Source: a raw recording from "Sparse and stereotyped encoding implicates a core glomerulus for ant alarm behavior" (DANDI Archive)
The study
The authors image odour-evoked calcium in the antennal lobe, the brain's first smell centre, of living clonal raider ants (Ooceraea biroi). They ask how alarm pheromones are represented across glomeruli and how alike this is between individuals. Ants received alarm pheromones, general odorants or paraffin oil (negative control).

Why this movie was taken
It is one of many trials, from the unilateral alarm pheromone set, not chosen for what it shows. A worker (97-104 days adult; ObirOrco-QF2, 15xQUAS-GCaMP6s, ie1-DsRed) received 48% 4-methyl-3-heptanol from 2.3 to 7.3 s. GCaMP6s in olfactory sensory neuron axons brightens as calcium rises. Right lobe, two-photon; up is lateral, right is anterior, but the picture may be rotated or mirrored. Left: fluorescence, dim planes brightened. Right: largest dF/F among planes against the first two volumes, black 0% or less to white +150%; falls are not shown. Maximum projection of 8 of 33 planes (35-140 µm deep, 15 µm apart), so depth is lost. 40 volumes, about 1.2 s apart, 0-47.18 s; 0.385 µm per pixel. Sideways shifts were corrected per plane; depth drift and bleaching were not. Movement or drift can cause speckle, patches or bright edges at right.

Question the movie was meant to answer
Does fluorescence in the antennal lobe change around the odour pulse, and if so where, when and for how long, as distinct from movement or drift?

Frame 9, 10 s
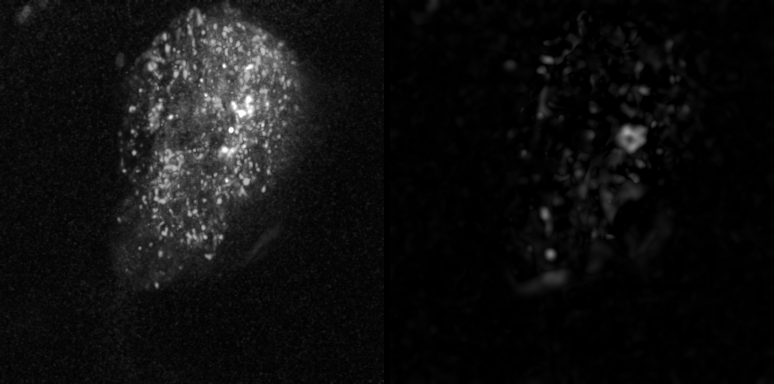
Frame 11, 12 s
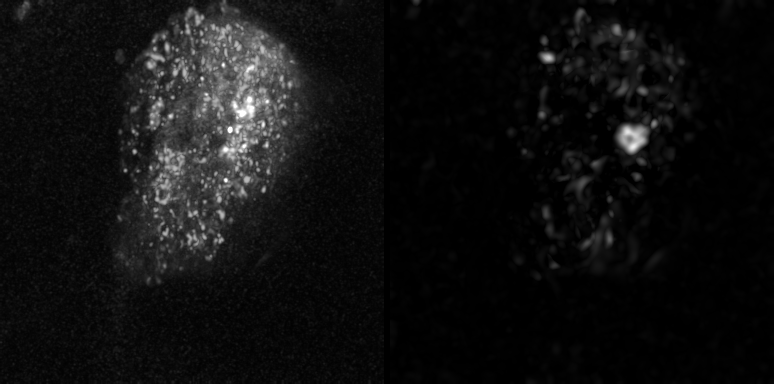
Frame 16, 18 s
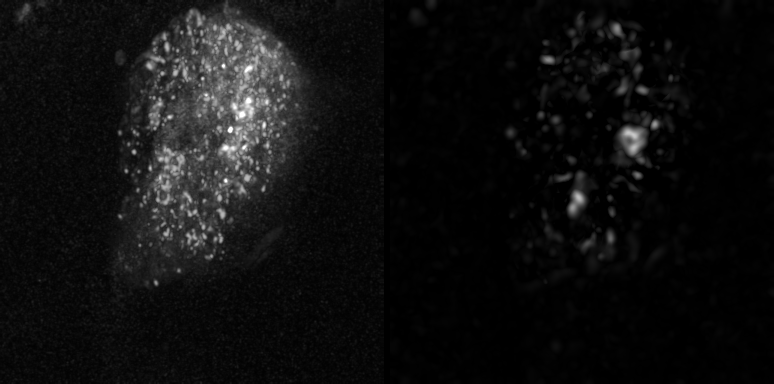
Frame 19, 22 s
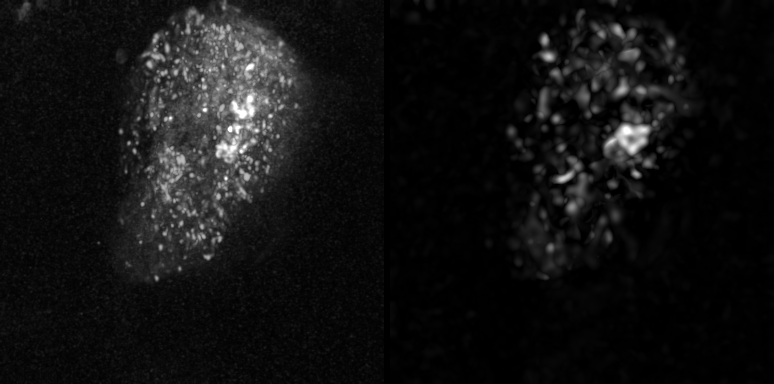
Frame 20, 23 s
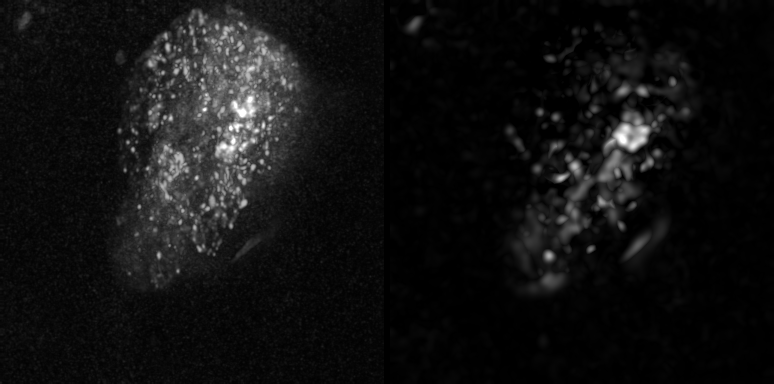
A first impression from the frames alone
One glomerulus-sized calcium signal builds after odour offset and lasts about 30 s. Seen: the ring is first strong at 8.5 s, after the 2.3-7.3 s pulse. It climbs for three more volumes to 12 s, peaks again at 21-23 s and fades from about 27 s. The course holds in the quietest volumes alone: moderate at 8.5 s, strong at 19 and 25 s, weak at 36 s, broken up at 41 s. Speckle elsewhere grows late, while the ring falls. Known: GCaMP6s decay can lengthen a signal but cannot keep raising it for several seconds. Inference: sensory terminals are still driven long after the valve closes, through odorant retained on the antenna or in the line, slow receptor deactivation, an off response, or relief of presynaptic inhibition. For an alarm signal, a persistent input in one channel could hold an alert state.

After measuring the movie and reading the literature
Late, long-lasting glomerulus response to alarm odour
In an ant smelling an alarm pheromone, one small unit of the smell centre brightened mostly after the 5-second puff ended and stayed bright for over 20 seconds; a clear match was seen in 2 of 3 ants given that dose, and late peaks are what the laboratory's published methods expect.

Four tests that the mechanism needs could not be run: a paraffin-oil trial, odour measured at the antenna, depth-resolved signed traces, and more than one pulse length.

The signal itself is real. A ring about 13 µm across in mid-lobe sits at baseline through the odour pulse, appears at 8.5 s, climbs to 12 s, stays high to about 25-29 s and fades. Nothing else in the lobe scores above a third of its late-rise score. The left panel shows the same rise and return. Sideways shifts nearby are half a pixel or less around onset, and the volumes most like baseline keep the course. Movement adds jitter and inflates the 21-23 s peak.

Two details need correcting. The faint early 'ring' is a separate spot to its lower left, already bright at 4.8 s. A second site also lights up late.

The clear late rise is present in 3 of 4 trials at 48%, from 2 of 3 ants; the third ant has only a small spot no stronger than its best site elsewhere. A slower ring follows 3% 6-methyl-5-hepten-2-one in another ant but is not the strongest late site there. At 3% heptanol in the first ant the mapped place is silent, though alignment is approximate.

Why so late? The laboratory's follow-up paper takes frames 1-5 as baseline because responses are not usually detected by then, and averages peaks over frames 9-14, which at 0.83 volumes a second is after the valve closes. Late peaks are therefore normal in this set-up. Earlier sites in some trials suggest that delivery is not the whole cause, but the evidence is thin: the best early site appears in 1 of this ant's 2 strong trials, the early spot is unstable in the repeat, and neither of the other two 48% ants has an early neighbour. An off response is possible but untested; the record's odour timing, 3-8 s, loosens the match with offset.

The movie keeps 8 of 33 planes and shows the largest rise among them over a two-volume baseline. That could merge neighbours at different depths, turn a depth shift into an apparent onset, and bias values upwards. It is unlikely to have made the whole repeated rise and return, but it could have made the early/late contrast.

Prolonged and off time courses in sensory axons are known in Drosophila. The source paper could not be opened. What remains new is narrow: a climb after offset, and a possible lag between neighbours in one ant. The lasting alert state is speculation.

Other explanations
1) Delivery tail (vial headspace, tubing, antenna holding an alcohol): about 50% as a major contributor, overlapping with the main explanation. For: 48% source; the laboratory averages peaks over frames 9-14, after the valve shuts. Against as sole cause: sites in one trial differ in time course, but that evidence is thin (see above).
2) Axial drift bringing a brighter structure into plane: about 8%. For: image similarity falls through the movie; detrended r = -0.53; in rec_15997149 similarity dips at 8.5-10.9 s just as the ring rises (0.81 to 0.76). Against: the ring returns towards baseline while similarity stays low, the volumes most like baseline show it, and it repeats in a second trial and ant.
3) Off response or release from presynaptic inhibition: about 12%. For: the ring is at baseline through the pulse. Against or loose: the record gives odour from 3 s for 5 s, not 2.3-7.3 s; frame times are volume starts; one pulse length; the 6-methyl-5-hepten-2-one ring shows no step at offset.
4) GCaMP6s kinetics alone: under 5%. Decay cannot raise the signal for four volumes.
5) Early spot A and the ring are one glomerulus seen at different depths: about 25% (raised). For: projection hides depth, A is unstable in the repeat, and no early neighbour is seen in other ants. Against: different places in the picture, no in-plane shift, and both are visible together in rec_16005069.

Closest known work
PMC11265976 (opened, most of the text): nearest. Same group, line, odour, concentration and pulse; time series in PGb and PGa, a post-pulse peak window, and a slower decline of 3-hexanone responses in PGb in old ants. Left as new: only the climb after offset and the possible lag between sites in one trial, neither described in the text retrieved. PMC5960692 (opened, passages): Drosophila sensory axons in glomeruli show on, off and prolonged time courses after 10 s odours, with near-rectangular pulses checked by photoionisation detector; same kind of phenomenon, different species and odours. PMC11449909 and PMC4177743 (abstracts only): stimulus-duration coding in pheromone receptor neurons of moths; SNMP1 for rapid activation and termination of pheromone activity in flies. PMC13733831 (abstract passages only): spontaneous activity in pupal O. biroi sensory neurons, a different matter.

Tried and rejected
Noise (disc scans): rejected for the main movie and two others, not for rec_16000020 or rec_15995400 on this score. Drift as sole cause (similarity, local shifts, left panel): judged unlikely, not excluded. Saturation: negligible. A tracheal-like structure as depth proxy did not track the ring (r = -0.16). An early-neighbour pattern across ants: sought and not found. The fast site of rec_16005069 in the main movie: not found. The main movie's second late focus in rec_16005069: weak, about 28-50 at 18-23 s. In the 3% trial a noisy spot about 26 px from the mapped place rises at 9.7-12 s (late score 38.9); not counted, but it could be the same glomerulus if registration is off. Much of rec_15997149 steps up at 8.5 s and stays up (movement); only the site returning to zero was counted.

